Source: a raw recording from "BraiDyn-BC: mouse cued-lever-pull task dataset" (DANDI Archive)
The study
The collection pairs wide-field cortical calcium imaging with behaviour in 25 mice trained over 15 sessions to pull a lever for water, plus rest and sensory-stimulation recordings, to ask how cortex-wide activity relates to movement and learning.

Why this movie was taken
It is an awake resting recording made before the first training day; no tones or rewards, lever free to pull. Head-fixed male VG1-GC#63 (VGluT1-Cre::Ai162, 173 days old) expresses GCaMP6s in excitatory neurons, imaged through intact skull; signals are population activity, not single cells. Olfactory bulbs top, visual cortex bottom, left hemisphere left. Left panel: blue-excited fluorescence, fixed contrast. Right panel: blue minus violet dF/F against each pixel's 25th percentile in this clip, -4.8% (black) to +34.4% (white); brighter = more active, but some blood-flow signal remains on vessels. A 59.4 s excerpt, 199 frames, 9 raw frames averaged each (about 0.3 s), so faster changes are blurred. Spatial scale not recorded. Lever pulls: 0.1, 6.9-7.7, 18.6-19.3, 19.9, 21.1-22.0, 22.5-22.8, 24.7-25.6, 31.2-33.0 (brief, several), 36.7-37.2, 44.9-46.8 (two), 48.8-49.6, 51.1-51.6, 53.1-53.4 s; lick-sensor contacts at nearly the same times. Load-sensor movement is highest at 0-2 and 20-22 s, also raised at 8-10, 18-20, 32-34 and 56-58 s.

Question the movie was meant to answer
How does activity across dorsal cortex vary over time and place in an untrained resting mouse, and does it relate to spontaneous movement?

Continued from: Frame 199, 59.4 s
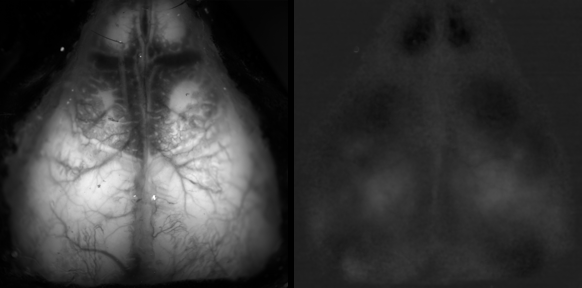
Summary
Excitatory neurons across dorsal cortex move between regional activity patterns, separated by quiet and read through slow GCaMP6s calcium signals. Pull-linked episodes recruit frontal motor and lateral somatosensory cortex on both sides, usually right-biased. This activity outlasts brief pulls by up to a second or so and persists through repeated ones (20-22, 31-34, 45-47 s), probably through motor output plus limb and face feedback.

A second pattern, a burst strongest in visual cortex with variable retrosplenial and frontal recruitment, starts at 15.9, 22.8, 30.0, 36.3, 44.1 and 51.0 s. It largely spares medial somatosensory-parietal cortex and often gives way to the sensorimotor pattern within 0.3-1.2 s. The medial areas dominate a third pattern, late in the first two episodes (1.8, 9.0 s) and in the surge without a pull at 55.5-57.6 s.

Most surges end within 1-2 s in troughs, probably mainly from reduced firing. Surface vessels darken 0.6-0.9 s behind cortical activity and have largely recovered in several troughs (3.9, 17.4, 39.3 s), though blood absorption may deepen others (57.6 s). Local activity, mostly weak but reaching about 16% at 15.0 s, fills the gaps.

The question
Partly. Activity varies over fractions of a second to seconds, mostly in left-right pairs, and clearly relates to movement before training. Averaged over 2 s, load-sensor movement correlates with lateral somatosensory (r about 0.9), frontal and medial (about 0.8) activity. Pulls repeatedly accompany frontal and lateral somatosensory activation (0.6, 7.8, 19.2, 32.1, 45.6, 49.8 s). Movement isn't required for strong activity, since the 15.9 s burst had no pull or raised load-sensor reading. The amount of movement also doesn't fix the pattern: lateral cortex dominates at 20.7 s, medial cortex at 56.1 s.

The movie cannot separate motor command, sensory feedback and arousal, because pulls and licks coincide, while whisking, eyes and posture are unseen. One minute in one mouse cannot test learning, and 0.3 s averaging blurs onset order.

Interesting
1. The visual-centred bursts recur every 6.3-7.8 s with similar maps. Three start within a second before a pull, which frequent pulling could give by chance. Similar bursts occur in this mouse's training-day recordings and in one other mouse, but not in minute-long rest clips of two others. Eye movements could drive them, since mouse visual cortex receives strong pulvinar input during saccades [PMC9534749]. So could abnormal synchrony: epileptiform events in some GCaMP6 lines exceed 10% dF/F, come at about 0.1-0.5 Hz and are bilateral, though usually frontal-lateral rather than visual [PMC5604087]. Confidence is high for the recurrence, low for the cause. Pupil and eye tracking, darkness and electrical recording would test this.

2. Medial somatosensory-parietal cortex behaves separately from lateral cortex, possibly reporting trunk or hindlimb movement. In another untrained mouse that moved but pulled only once, these areas dominated the movement-linked activity. Confidence is moderate for the separation, low for the cause. Body video and sensory mapping of this mouse would help.

3. The olfactory bulbs often diverge from cortex, very low at 15.9 s and active at 34.8 s while cortex is quiet. Sniffing could drive them, but blood flow, motion or poorer correction could too. Confidence is high for the divergence, low for a neural cause. Nasal airflow recording and a calcium-insensitive GFP control would test it.

